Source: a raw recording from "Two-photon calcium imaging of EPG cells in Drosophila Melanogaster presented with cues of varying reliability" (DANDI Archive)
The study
Head-fixed Drosophila walk on an air-supported ball with a vertical stripe on a 360-degree LED panorama and/or wind as direction cues. The authors ask how cue reliability shapes the head-direction signal and how cues are combined and learned.

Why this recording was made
It is one of many, here with bright stripe and wind together, both in closed loop (moving with the fly's own turns). Adult female, fly 45, 60D05/GCaMP7f. EPG compass neurons are imaged by two-photon in the protocerebral bridge, a row of glomeruli running across the frame; each half maps the full circle of directions. GCaMP7f brightens with calcium. Top: fluorescence, mean of 12 planes. Bottom: rise above each pixel's 20th percentile in this clip, so steady signal is removed and leftover brain movement can show. 183 frames over 0 to 59.48 s, about 0.33 s apart, each averaging 3 volumes; fixed contrast, motion-corrected in plane, smoothed; possibly mirrored; scale not recorded. Ball heading, sampled every 1.5 s, changes mainly between about 3 and 18 s (cumulative range about -5 to 138 degrees), then stays near 115. The clip had the most turning of three random stretches and may be uneventful.
Question: where along the bridge is EPG activity, and how do its position and brightness relate over time to the fly's turning?

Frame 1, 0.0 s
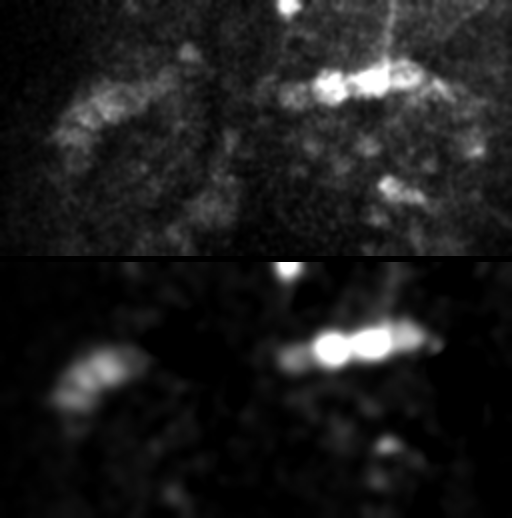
The EPG neurons hold the fly's sense of direction as a localized bump of activity. In other work, their dendrites tile the ellipsoid body ring, where local excitation and broad inhibition, partly through Δ7 neurons in the bridge, favour a single bump. Turning signals shift it by way of PEN neurons, while visual and wind inputs through ring neurons anchor it to the world. EPG axons carry a copy to each half of the bridge, so one heading should appear as two bumps that move together along the row. Here stripe and wind both follow the fly's turns, so the test is whether the bumps travel as she turns and settle when she stops.

Before the main turn, the compass already holds a heading. GCaMP7f is high in about three or four neighbouring glomeruli in the inner to middle part of one half, and weaker across the outer to middle part of the other, a pairing that fits the repeated map. Both patches also rise above their low-percentile baseline, so these glomeruli must be dimmer for part of the clip. The dimmer half may reflect expression or tissue depth rather than weaker firing. The compact bright spot above the bridge is probably an EPG cell body, and the thin process a neurite joining the bridge.

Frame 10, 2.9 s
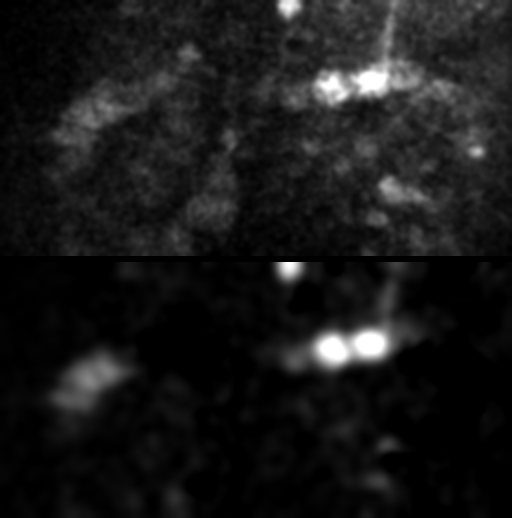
The EPG bump makes a small excursion and starts back while its core holds, so the compass wobbles slightly around one heading before the main turn. In the brighter half, the same two neighbouring glomeruli keep high GCaMP7f, while the outer flanking glomerulus fades by more than 40% until about 2.3 s and then begins to recover by 2.9 s; the inner flank changes less. The other half fades mostly along its inner edge and recovers with it. Both losses fall on the same side along the row, as expected if two copies of one ring bump lose the same flank, so the bump probably drifted by about 30 degrees toward its other flank and partly returned. No new glomerulus joined ahead.

The ball stays within about 5 degrees of its start, so this is a drift in the EPG network or a very brief turn between heading samples. The flank's EPG neurons probably fired less, through weaker excitation or stronger inhibition. The core also dims, by roughly a tenth or less, so the bump weakens a little. The neurite's brightening could reflect slight depth movement, which may contribute to the dimming.

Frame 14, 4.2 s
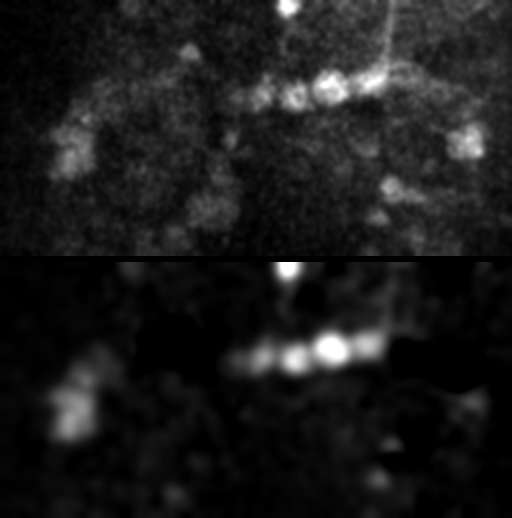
The compass is now clearly travelling, as the ball heading starts to change. The bump first edges back: by 3.6 s the brighter half's outer flank regains GCaMP7f while the dimmer half shifts slightly inward, so the earlier flank fade was probably a small, reversible wobble. It then reverses within about 0.6 s. Two more inner glomeruli light up in the brighter half as its outer core glomerulus dims, and the other half's activity slides toward its outer end. Both copies thus move the same way along the row, as one rotating ring bump predicts.

The brighter half's outermost glomerulus also switches on, probably the bump wrapping round the circular map. Its weak rise above baseline suggests it is active for much of the clip.

PEN turning input probably recruits the leading EPG neurons, while inhibition quiets the trailing ones. Slow GCaMP7f decay and volume averaging may broaden the moving bump. The 1.5 s heading samples cannot show whether it leads or lags the turn.

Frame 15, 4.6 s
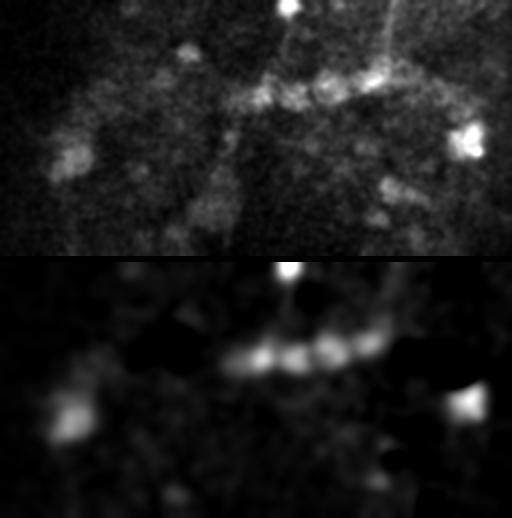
The compass bump is now rotating fast, wrapping round the end of its map in the brighter half. Over about 0.3 s, the outermost glomerulus there jumps to the strongest GCaMP7f in the bridge, while the former core glomeruli fade and the innermost holds or rises slightly. Inner and outer ends of one half represent neighbouring directions on the ring, so these separated patches are probably one bump. This strengthens the earlier wrap reading.

The dimmer half's activity shrinks to its outer end. A faint gain near the midline could be that copy wrapping to its own inner end, but the boundary between halves is uncertain here.

The trailing glomeruli are dimmed but not dark, probably because calcium and GCaMP7f clear slowly and volumes are averaged, so the bump looks broader than EPG firing. Brain movement is unlikely to raise one glomerulus while lowering others so selectively. The ball is turning in this period, as PEN-driven rotation would predict, but coarse sampling still hides the lag.

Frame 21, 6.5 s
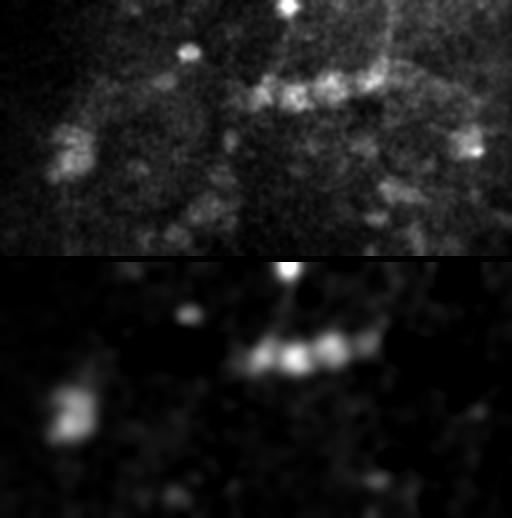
The compass bump pauses at its wrapped position, then backs up as the fly turns back. Until about 5.2 s the brighter half's outermost glomerulus keeps strong GCaMP7f while the glomeruli just outside the innermost keep fading, so the bump briefly stays near the end of the map. From 5.6 s this reverses: the outermost glomerulus loses its rise above baseline within about a second, and the second and third inner glomeruli recover to become the peak.

The other half's outer patch extends slightly inward, so both copies shift the same way, opposite to the earlier rotation. The faint midline signal also fades alongside the outermost glomerulus, supporting the idea that it was the dimmer copy's wrapped edge.

The ball heading falls from 85 degrees at 4.5 s to 59 at 6.0 s, so the retreat accompanies a real turn back and need not be a correction of an overshoot. PEN drive probably switched direction, with inhibition silencing the former leading EPG neurons. The bump retreats by a few tens of degrees, about the size of the ball's turn. Indicator decay probably makes the retreat look more gradual than the change in firing.

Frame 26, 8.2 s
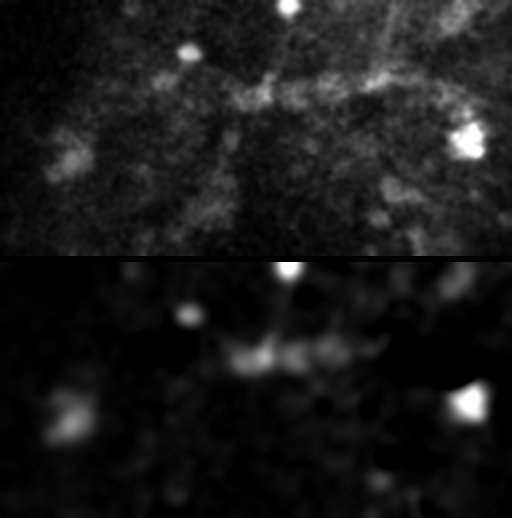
The compass holds its backed-up position for about a second, then rotates forward again and wraps round the map a second time. Until about 7.5 s the brighter half's second and third inner glomeruli keep most of their GCaMP7f, while its outermost glomerulus only flickers upward. The ball meanwhile turns back further, from 59 degrees at 6.0 s to 41 at 7.5 s, yet the bump does not retreat with it, so compass and ball are not locked degree for degree here. From 7.8 s the inner glomeruli fade, the innermost stays bright, and within about 0.3 s the outermost jumps to the strongest signal in the bridge.

The other half's patch dims and shrinks toward its outer end, while faint signal on its side of the midline rises, fitting that copy's wrap to its own inner end. This repeats the earlier sequence, which supports the wrap reading.

PEN drive probably resumed in the original direction as the fly turned forward, with inhibition suppressing the trailing EPG neurons. The abrupt peak may reflect stronger drive during a faster turn, as bump amplitude rises with rotational speed in other work [PMC9729112]. A patch newly visible outside the bridge hints at some tissue movement, but steady cell bodies argue against that explaining the opposite changes.

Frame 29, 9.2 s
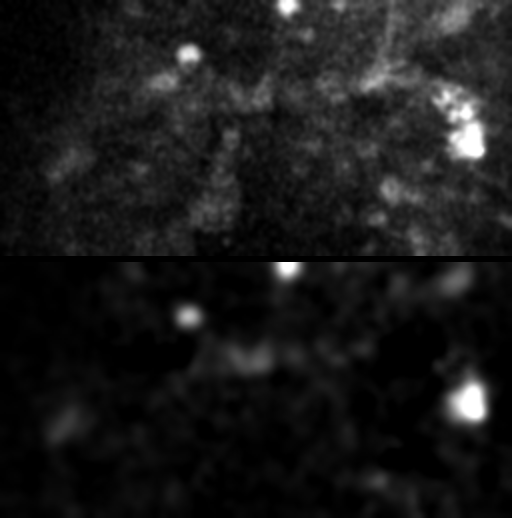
The compass carries its second wrap through, and the EPG bump now occupies the outer end of the brighter half rather than being split across the map's edge. By 8.5 s, the glomerulus next inward from the outermost gains strong GCaMP7f, while the second and third inner glomeruli drop quickly and the innermost fades more gradually through 9.2 s. The other half's outer patch also declines, while its faint inner end beside the midline stays raised and a spot farther out brightens modestly, so both copies continue in the same direction. This goes beyond the first wrap, which stalled and reversed.

The ball agrees, having turned forward from 41 degrees at 7.5 s to 102 at 9.0 s. PEN drive probably recruited the next EPG neurons while ring-wide inhibition, with lingering calcium clearing, emptied the trailing ones. The outermost glomerulus is too bright at this contrast to locate the exact peak.

The newly lit glomerulus barely rises above its own 20th percentile, so it must be about this bright or brighter for most of the clip. That suggests the bump is nearing the heading where it will later dwell.

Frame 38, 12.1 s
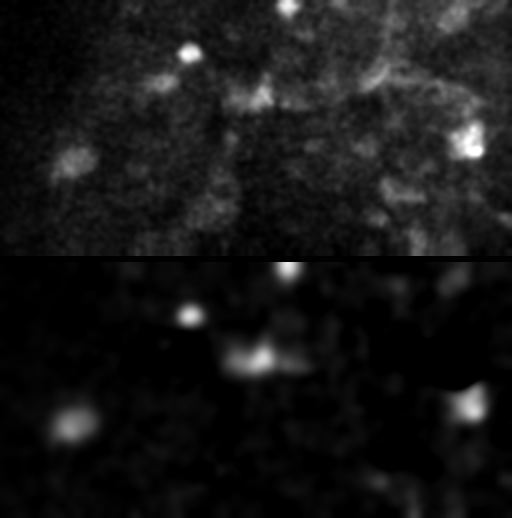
The compass holds its new heading for about two seconds, then backs up toward the edge of the map as the fly turns back. From 9.2 to 11.1 s the brighter half's outermost and next inward glomeruli keep strong GCaMP7f, while the dimmer half's outer end fades and begins a faint return. By 11.8 s the next inward glomerulus has dropped sharply. The brighter half's innermost glomerulus and the dimmer half's outer end then rise together, and by 12.1 s the outermost glomerulus itself weakens.

These changes fit both copies moving opposite to the second wrap, each again split across its map edge. The opposite brightness changes, with cell bodies fairly steady, argue against tissue movement.

The ball is nearly still during the hold, at 102 to 105 degrees from 9.0 to 10.5 s, and then turns back to 43 by 12.0 s. The bump steps back by roughly 50 degrees, so a real turn with reversed PEN drive explains the retreat without needing a pull from the cues. The hold suggests recurrent excitation and steady cues sustaining the bump.

The next inward glomerulus has now fallen well below its low-percentile baseline, so the bump is leaving the suspected dwell position.

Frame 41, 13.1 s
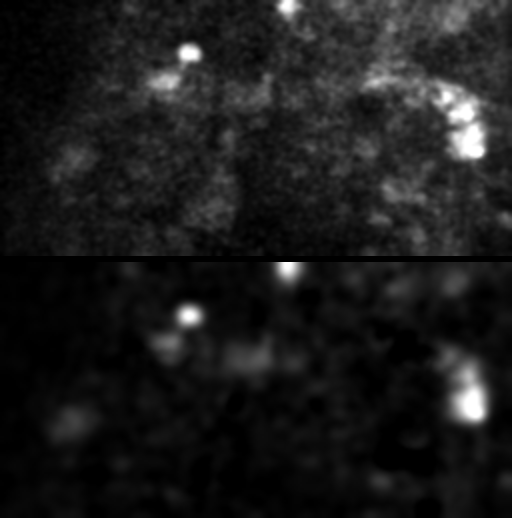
The compass backs up only briefly, then swings forward across the map's edge for a third time as the fly turns forward again. Until 12.4 s the bump still retreats: the brighter half's outermost glomerulus dims while its second inner glomerulus gains GCaMP7f. By 12.7 s this starts to reverse, and within the next 0.3 s the outermost glomerulus surges and the next one or two inward light up with it. The brighter half's innermost glomerulus and the dimmer half's outer end, its partner on the map, collapse together, while the patch farther out from the midline in that half brightens, so both copies again advance together.

PEN drive probably flipped back to the original direction while inhibition shut down the trailing EPG neurons. The ball supports a real, fast turn: its heading samples climb from 43 degrees at 12.0 s to 138 at 13.5 s, the largest step between samples in the clip. The next inward glomerulus now exceeds its low-percentile baseline more than at 9.2 s, so activity there is stronger than before, as faster turning could produce. The bump is back near the suspected dwell position.

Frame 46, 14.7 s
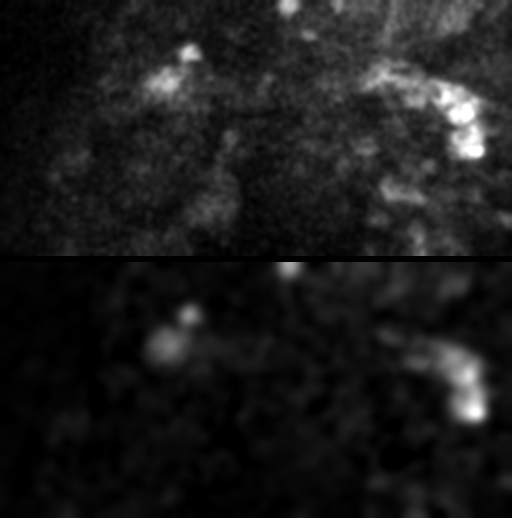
The compass completes its third crossing of the map's edge, then slows into a small further advance as the bump broadens and weakens at its trailing end. Within about 0.3 s, the second and third glomeruli from the brighter half's outer end gain GCaMP7f while the dimmer half's outer end fades. The outermost glomerulus then loses its rise gradually, mostly after 13.7 s, as a weak leading flank appears farther inward. The brighter half's innermost glomerulus nearly goes dark and the dimmer half's main patch widens, so both copies advance together.

The ball reads 138 degrees at 13.5 s, so the fast swing ends as the turn does. PEN drive probably weakened then, leaving recurrent excitation to hold the EPG bump while inhibition and calcium clearance lowered the trailing edge. The bump's peak does not fall: the second glomerulus from the outer end stays about as bright as it was just after the crossing.

Both putative cell bodies also dim, so they are not the steady reference assumed earlier. Falling somatic calcium or a depth shift could explain this, but a depth shift alone would not readily make the leading flank gain as the trailing end fades.

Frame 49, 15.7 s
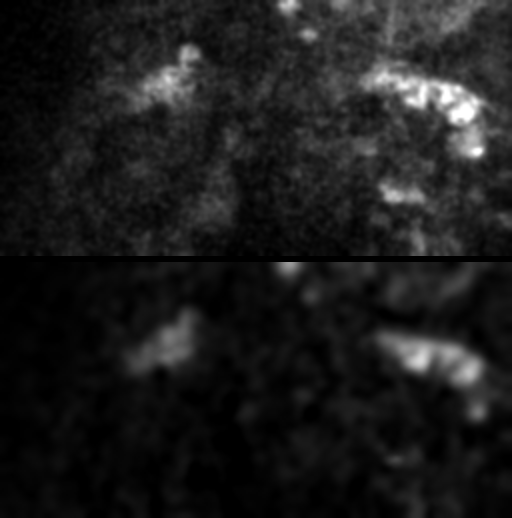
The compass starts advancing again after its slowdown, gradually at first and then faster after about 15.4 s. In the brighter half, the outermost glomerulus loses most of its rise above baseline, while the weak leading flank strengthens to match the second and third glomeruli, and GCaMP7f also rises toward the inner end. The dimmer half's patch spreads outward from the midline in the last 0.3 s, so both copies move together again, now without crossing the brighter half's map edge.

The ball does not show this advance: its heading is 138 degrees at 13.5 s and 135 at 15.0 s, while both copies of the bump move on by roughly 25 to 30 degrees within the interval. The bump may be drifting under its own network dynamics, the stripe and wind may be pulling it, or the fly may have made a brief turn between samples; PEN drive in the same direction is therefore only one option. The bump spans several glomeruli, partly because the indicator decays slowly.

The bump has passed the suspected dwell position. The cell body beside the dimmer half dims while one nearer the midline brightens, which a uniform brightness loss cannot explain.

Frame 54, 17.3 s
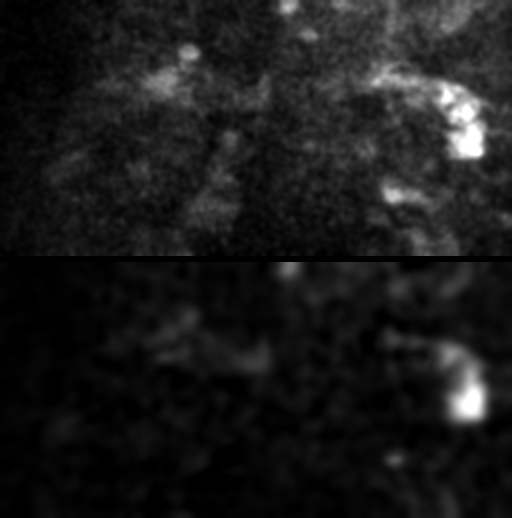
The compass backs up from its furthest advance, in two steps separated by a brief wobble forward. From 15.7 to 16.3 s the brighter half's outermost glomerulus regains GCaMP7f while the leading flank fades. By 17.0 s the flank has partly recovered and the outermost has weakened. Then within about 0.3 s the outermost surges to the strongest rise above baseline in the bridge and the flank collapses. The dimmer half's main patch falls as faint signal rises nearer the midline, so both copies step back together, by about 25 degrees in the last step.

The first step and the wobble have no matching turn in the ball, which holds at 135 to 133 degrees from 15.0 to 16.5 s, so they are probably drift in the EPG network or very brief turns. The last step fits the start of the ball's return toward 115 degrees, reached by 18.0 s, although the samples cannot time it. PEN drive probably flipped direction then, with inhibition shutting off the abandoned flank; a pull from stripe and wind could also contribute.

The outermost glomerulus now far exceeds its low-percentile baseline, so the bump may have gone back past the dwell position.

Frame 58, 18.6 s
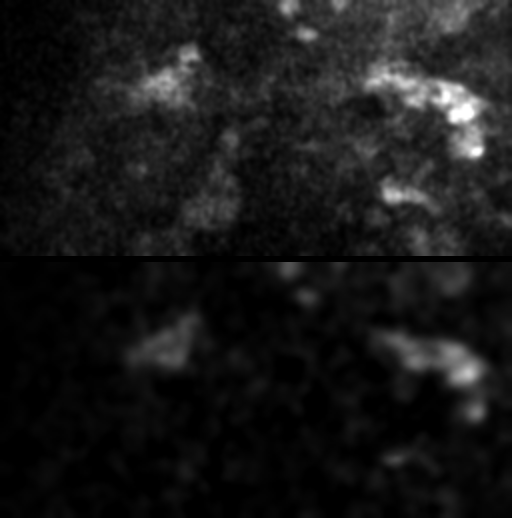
The compass advances again, undoing the last backward step. The EPG bump first holds until 17.6 s, with the brighter half's outermost glomerulus strongest. By 18.0 s that glomerulus starts to lose GCaMP7f, and by 18.6 s little of its rise remains, while the leading flank refills toward the inner end. The other half's main patch strengthens from 17.6 s and later spreads outward as the faint midline signal fades, so both copies move forward together, by about 25 to 30 degrees.

The change takes nearly a second and leaves a broad, lower bump, slower than the preceding swing. PEN drive could have turned forward again, recruiting the leading EPG neurons while inhibition and calcium clearance emptied the trailing ones.

The ball turned back from 133 degrees at 16.5 s to 115 at 18.0 s, and no forward turn of the ball appears in its samples to match this advance. It could be a small turn and return between samples, or stripe and wind pulling the bump back after it retreated too far. The bump is again well beyond the position it held from 9 to 11 s, so the dwell heading suspected then may have been placed too far back.

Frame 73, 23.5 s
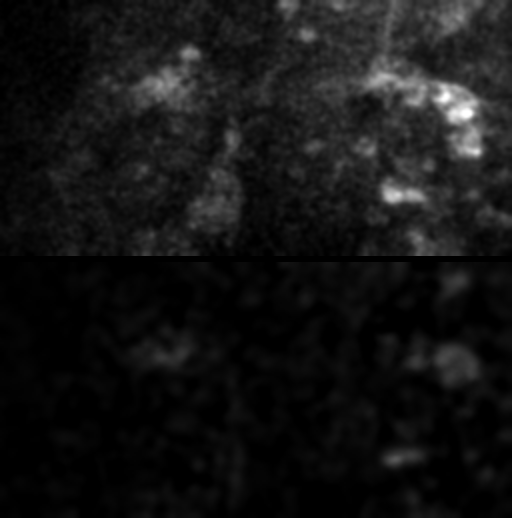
The compass stops travelling and settles, and its bump weakens in place as the fly's heading stays near 115 degrees. The brighter half's outermost glomerulus briefly regains GCaMP7f at 19.6 s, then falls to its baseline by about 20.9 s. The leading flank fades more slowly, mostly after that, leaving the second and third glomeruli from the outer end as the centre. The other half's patch also fades without clearly shifting, so both copies lose amplitude together rather than rotate.

With turning over, PEN drive has probably dropped, leaving recurrent excitation, stripe and wind to hold a smaller bump. In other work, bump amplitude rises with rotational speed, partly through dopamine from ExR2 neurons [PMC9729112], so its fall here fits a fly that has stopped turning. The fall outlasts indicator decay, so EPG firing probably declined gradually, though a newly clear process above the bridge hints at some depth shift.

The outermost glomerulus shows no rise above baseline, yet it is still over one and a half times as bright as when the bump lay elsewhere at the start, so the baseline subtraction hides steady activity there. The bump has settled close to where it stood at 18.6 s, about 50 to 60 degrees beyond the position it held from 9 to 11 s.

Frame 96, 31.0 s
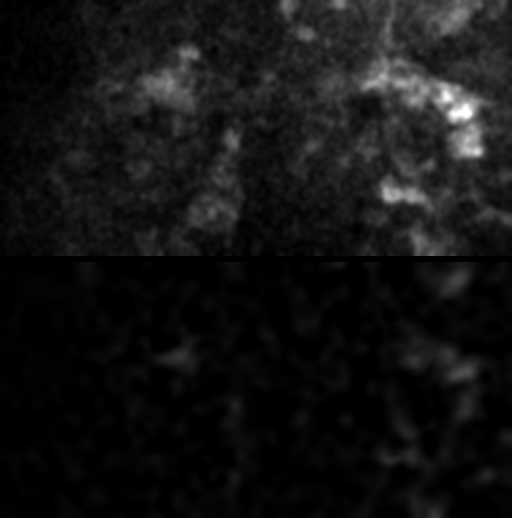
The compass holds one heading with a small bump, as expected with the ball reported near 115 degrees, but the bump wavers slightly around it. In the brighter half, the second and third glomeruli from the outer end stay the most consistent site of raised GCaMP7f. The inner flank strengthens around 25 and 29.4 s, and near 28 s the outermost glomerulus briefly regains a faint rise. The other half's patch weakens a little and wavers in step, spreading outward when the brighter half leans inward and drawing toward the midline when it leans outward. Each swing is only about 10 to 20 degrees and none lasts, so this is wobble around a held heading, not travel.

With little turning, opposing PEN inputs are probably near balance, while recurrent excitation and the two agreeing cues keep the bump in place. Matched movement in both halves is what a wobble of one ring bump predicts, from noise in EPG firing or turns too brief for the heading samples. Residual tissue movement could add to it, since the bridge-edge signals change shape too.

The small rise does not measure the whole bump: during a long dwell, the 20th percentile absorbs steady firing.

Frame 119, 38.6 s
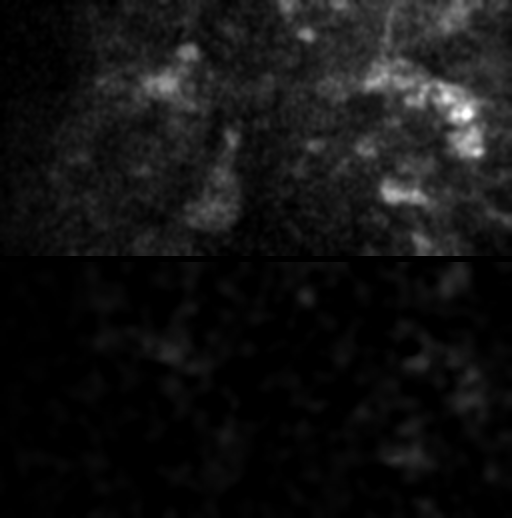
The compass keeps holding the same heading while the reported ball heading stays near 115 degrees, with a small wobble but no sustained travel. In the brighter half, the outermost glomerulus and its inward neighbours rise briefly near 32 s and more weakly at 37.3 s, while between these times the faint rise leans inward, most clearly near 33.3 s. The other half moves in step: its signal draws toward the midline when the brighter half leans outward and spreads away from the midline when it leans inward. These matched swings, about 15 to 35 degrees at the largest, fit a real wobble of one ring bump. The ball samples, 115 degrees throughout, show no turn to match, so noise in the recurrent EPG circuit or very brief turns are the likeliest causes.

By 38.6 s little rises above baseline anywhere in the bridge, yet GCaMP7f stays strong in the outer glomeruli of the brighter half and in the other half's patch. The second glomerulus from the outer end is still more than twice as bright as when the bump lay elsewhere at the start, so much of this is a steady bump absorbed into the 20th percentile rather than resting fluorescence. Recurrent excitation and the two agreeing cues probably sustain it, with PEN inputs from the two sides close to balance.

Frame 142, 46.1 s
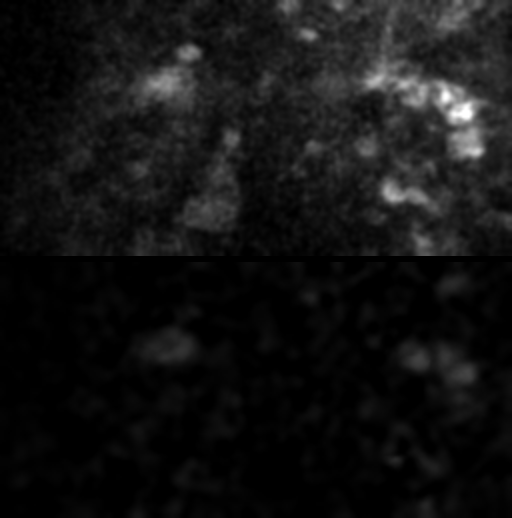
The compass still holds its heading, and its bump only flickers and wavers weakly. Until 43.5 s the faint rise stays mainly among the brighter half's outer glomeruli. By 44.8 s the outermost has lost its rise while the inner flank gains GCaMP7f; the outermost regains a little at 45.8 s, and at 46.1 s the second and third glomeruli rise together beside the flank. The other half's patch also strengthens at 46.1 s and widens slightly. These changes come and go within a frame or two, so they do not show a lasting gain in EPG firing.

The two halves waver together only loosely here, so part of the change is probably noise in the signal and part a very small wobble of the ring bump. Weak PEN drive or noise in the recurrent circuit could produce such a wobble, while stripe and wind keep the bump from travelling; the ball stays at 115 degrees. The putative cell body near the midline does not brighten, so a general brightness increase is unlikely. The inner part of the brighter half changes shape, so residual tissue movement could contribute to the apparent lean.

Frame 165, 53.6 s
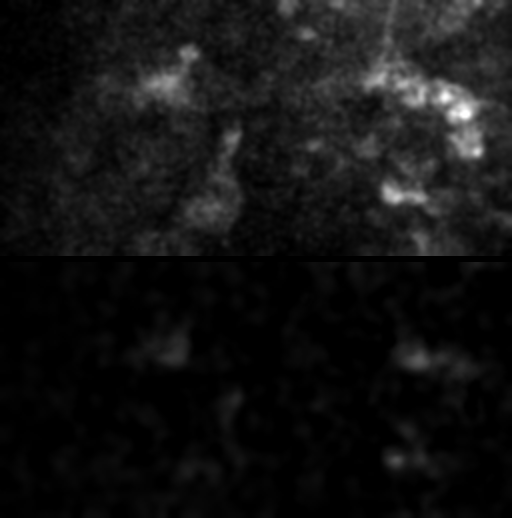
The compass keeps its heading with a small, wavering bump, consistent with the ball staying near 115 degrees. The flicker at 46.1 s did not last, and the rise in the brighter half's inner flank and in the second and third glomeruli falls back to a faint level. Around 49.7 s activity sits slightly toward the brighter half's outermost glomerulus, with a little more signal at the other half's inner end; by 51 s both of these have fallen and the bump leans the other way. By 53.6 s the brighter half's inner flank has risen again, more than its outer neighbours, while the other half's patch stays near its usual place, so this last lean is unlikely to be a real turn.

The earlier matched lean is only about 10 degrees and fits a small wobble of the ring bump. Recurrent excitation and the two agreeing cues probably still hold it, with drifts in EPG firing around one heading. Signal outside the bridge, beneath the brighter half, rivals the bump's small rise at times but its overall brightness does not grow, so it gives no clear sign of a slow depth shift.

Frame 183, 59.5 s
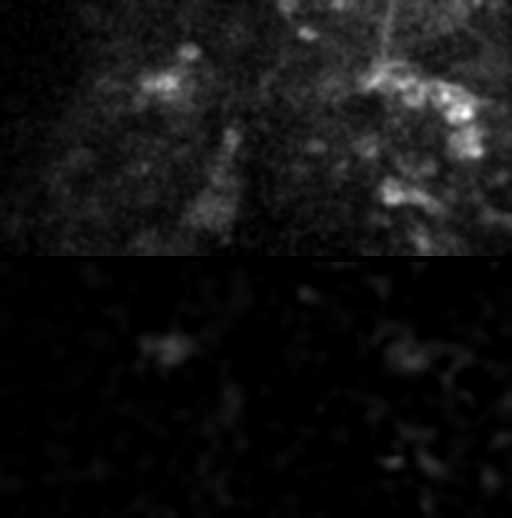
The compass ends the clip still holding its heading, with only a slow, weak wavering within the bump. In the brighter half, the faint rise moves from the inner flank to the outer glomeruli, including the outermost, by 55.6 s and stays mainly there until about 57.5 s. It then returns to the inner flank, and the outer rise is nearly gone by 59.5 s. The other half shows a partly matching swing: at 56.9 s its inner end brightens and its outer edge fades as the outermost glomerulus peaks, and by 59.5 s its outer edge has recovered. The ring bump therefore probably wobbled by about 10 to 15 degrees and came back, with no turn in the ball samples. Thin, edge-like rises along the outer glomeruli at the end point to slight tissue movement as well.

Over the whole clip, the bump made its large moves forward and back with the ball's turns, then stayed put near 115 degrees. It was brighter before and during the turning than after it, although the ball was nearly still for the first 3 s. That fits PEN turning input moving the bump, and recurrent excitation with the stripe and wind holding it. Smaller moves near 15 to 18.6 s had no clear partner in the ball, and each cue's share remains unresolved.

